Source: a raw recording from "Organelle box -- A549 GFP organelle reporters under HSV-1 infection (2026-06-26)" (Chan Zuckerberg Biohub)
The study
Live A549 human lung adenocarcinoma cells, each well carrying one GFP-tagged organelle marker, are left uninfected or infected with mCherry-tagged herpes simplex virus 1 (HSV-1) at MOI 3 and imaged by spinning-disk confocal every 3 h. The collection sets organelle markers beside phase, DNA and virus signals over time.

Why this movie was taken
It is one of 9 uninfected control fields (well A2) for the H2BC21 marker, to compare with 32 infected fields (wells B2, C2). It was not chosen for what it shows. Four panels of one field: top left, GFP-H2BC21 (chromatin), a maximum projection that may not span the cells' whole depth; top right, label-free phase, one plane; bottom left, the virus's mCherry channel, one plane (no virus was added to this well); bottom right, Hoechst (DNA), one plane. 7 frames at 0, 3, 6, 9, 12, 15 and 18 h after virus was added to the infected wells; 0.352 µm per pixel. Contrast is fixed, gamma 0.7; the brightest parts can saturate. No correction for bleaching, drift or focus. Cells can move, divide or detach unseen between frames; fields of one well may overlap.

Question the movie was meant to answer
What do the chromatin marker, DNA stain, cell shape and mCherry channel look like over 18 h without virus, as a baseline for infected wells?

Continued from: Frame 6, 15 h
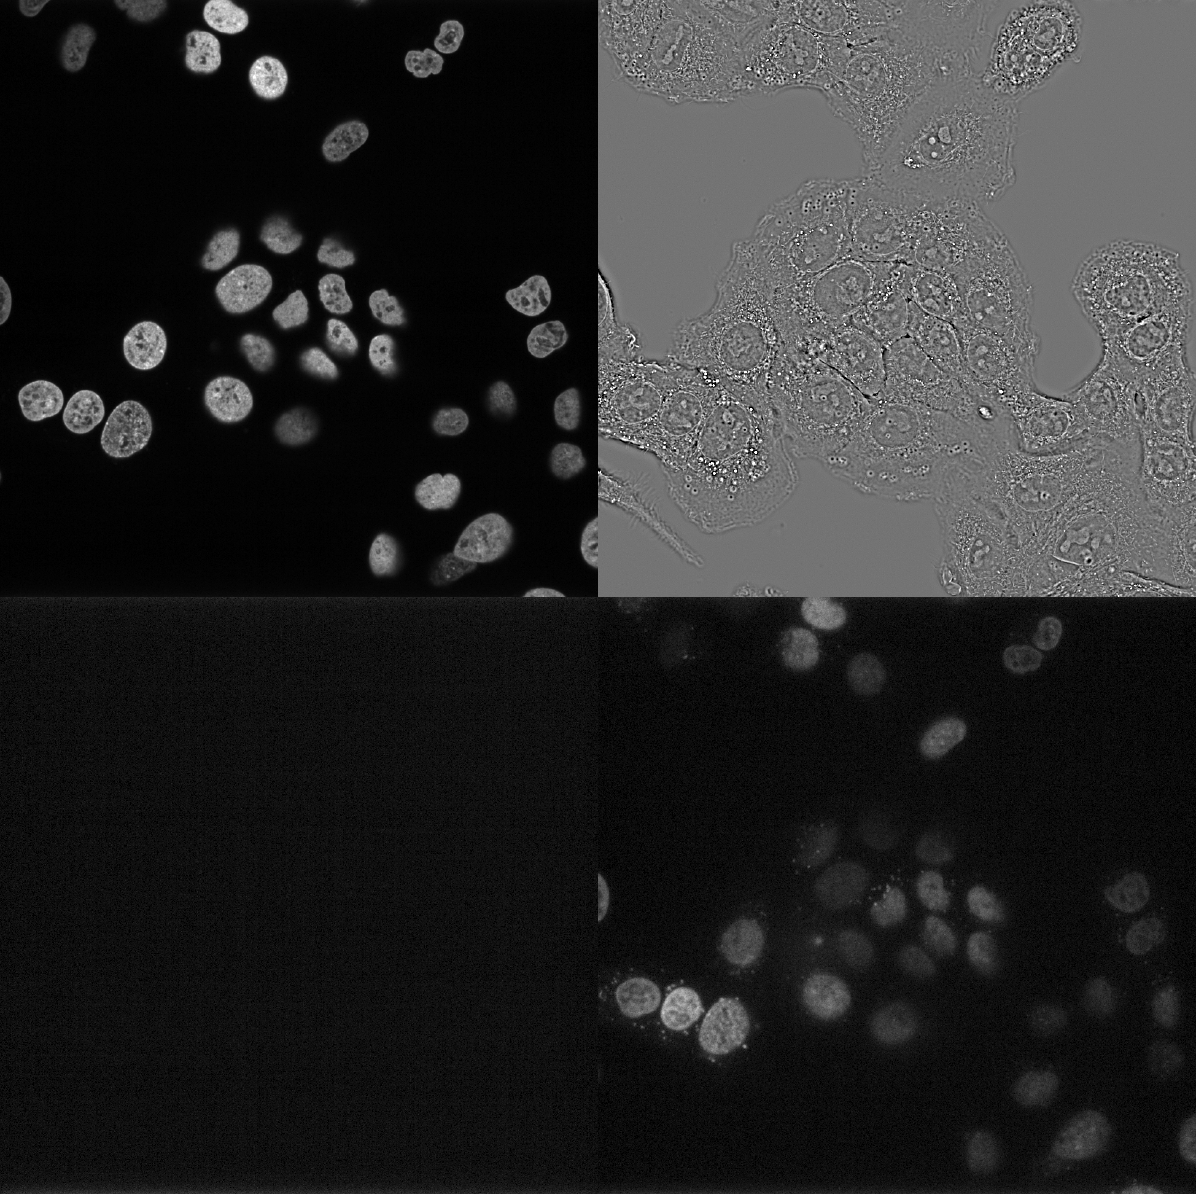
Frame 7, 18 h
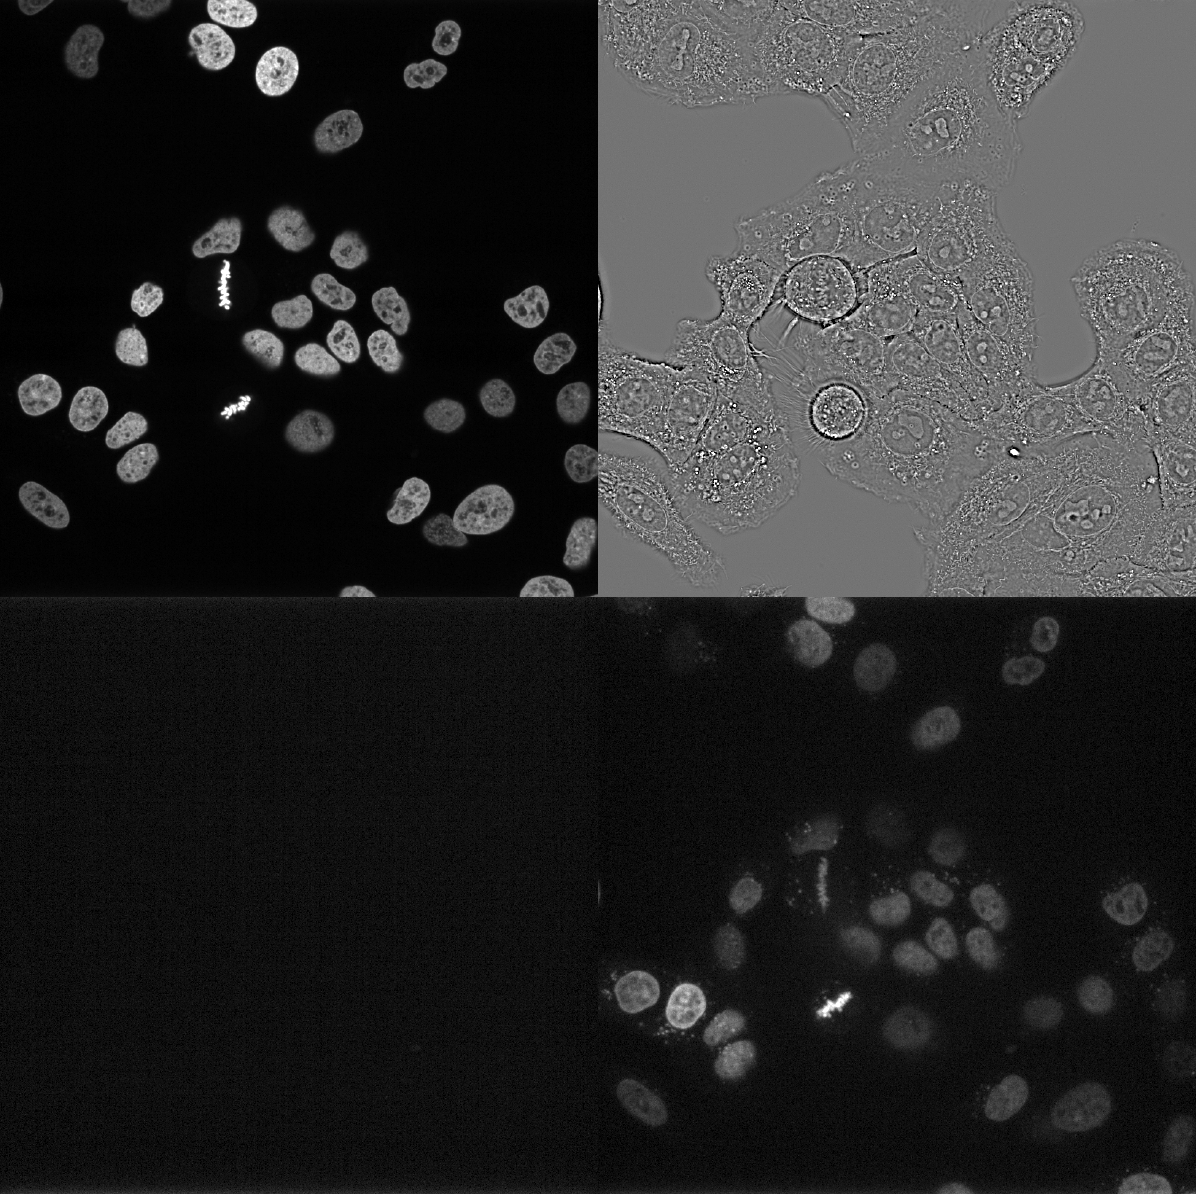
Division resumes: two cells of the central island that had large interphase nuclei at 15 h are now in metaphase. Their H2B is packed into narrow plates about 19 and 13 µm long, seen edge-on, so each spindle axis lies roughly parallel to the substrate. In phase both cells have rounded, and retraction fibres still tie them to ground they had covered, probably anchoring them for re-spreading. Hoechst is much weaker in one plate because that cell already held little dye: each plate carries nearly all the Hoechst signal its nucleus had at 15 h, packed into a smaller area.

Two more large nuclei, left of the island, have each become two smaller ones, so those cells passed through mitosis unseen. All four mothers were probably in G2 at 15 h, so the pause was only a short gap. One daughter nucleus has a small point toward its sister, perhaps a last chromatin link.

The lower-left cell has spread back into view. The teardrop nucleus has rounded while still touching its dimmer neighbour, which has about half its mean H2B; sisters born in this interval match within about 10%, weakening the bridge interpretation further. The upper-right pair still shows no boundary between its nuclei, and the dead cell's DNA speck is gone. mCherry shows no infection-like signal, so the baseline is continued cycling.

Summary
Uninfected A549 cells kept cycling for 18 h. H2B stays on DNA through mitosis, so GFP-H2BC21 followed chromatin from textured interphase nuclei into compact chromosomes and back. Telophase-like sisters seen at 0 h had re-spread by 3 h. A prometaphase cell and a telophase pair at 6 h had become interphase daughters by 9 h. Around seven more nuclei were replaced by pairs between 9 and 12 h, none were mitotic at 15 h, and two metaphase plates appeared at 18 h. Most of these mitoses fit within one 3 h interval, so much of each division went unseen. Chromatin-containing objects rose from roughly 26 to 41, mainly by division, although some cells crossed the field edges. The islands spread and joined. One broad cell disappeared and a blebbed, probably apoptotic body stood beside its place by 3 h; its H2B had almost vanished by 15 h. Neighbours covered the gap, but engulfment of the debris is unproven.

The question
The movie answers clearly for this field and partly as a general baseline. At every time point, interphase nuclei keep fine H2B texture with dark nucleolar gaps and matching Hoechst, with no general shift of chromatin to the nuclear edge. Two other control fields of the well also gained nuclei and kept mCherry at background, whereas in an infected C2 field many nuclei had become H2B rings and mCherry filled many cells by 12 h. Mitotic condensation is normal (0, 6, 9 and 18 h), as are lobed young nuclei. Cells stay spread except around division or death. At 18 h a barely visible mCherry speck coincides with debris in phase and is probably autofluorescence. Median nuclear Hoechst fell by about 70% over 18 h in all three control fields, while H2B in this field fell only slightly. The loss varies from cell to cell without division, so cell-specific dye loss, probably with bleaching and dilution, rules out Hoechst intensity as a measure of DNA content. One field cannot give death or division rates for the well.

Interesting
1. The upper-right sisters touch as two cells at 3 h but share one outline from 6 to 18 h, with small, still-lobed nuclei. Another pair, plainly two cells at 6 h, also lost its visible boundary at 9 h but showed a cleft again from 12 h; the upper-right pair never did. Late cytokinesis failure is likely, with low to moderate confidence. Membrane and midbody markers, imaged every few minutes, would test it; p53 and p21 staining would show whether the cell arrests.

2. One nucleus tapers at 6 h, trails an H2B thread at 9 h, and is large and rounded beside a dimmer nucleus at 18 h. The neighbour holds only about a third to a half of its mean H2B, whereas eleven likely sister pairs in this field match within about 15%, so these two are probably not sisters. The thread could still be a bridge to a cell outside view, or a nucleus deformed by migration. Confidence is low, because the far end left view. Frequent z-stacks with lamin and BAF markers would help.

3. The prometaphase-like cells at 6 and 9 h remain flat, whereas both metaphase cells at 18 h are round with retraction fibres. Chromosome condensation may precede rounding, or broad cells may round less. Confidence is low to moderate from so few cells. Minute-scale phase and H2B imaging, with perturbed adhesion or actomyosin, would separate these.

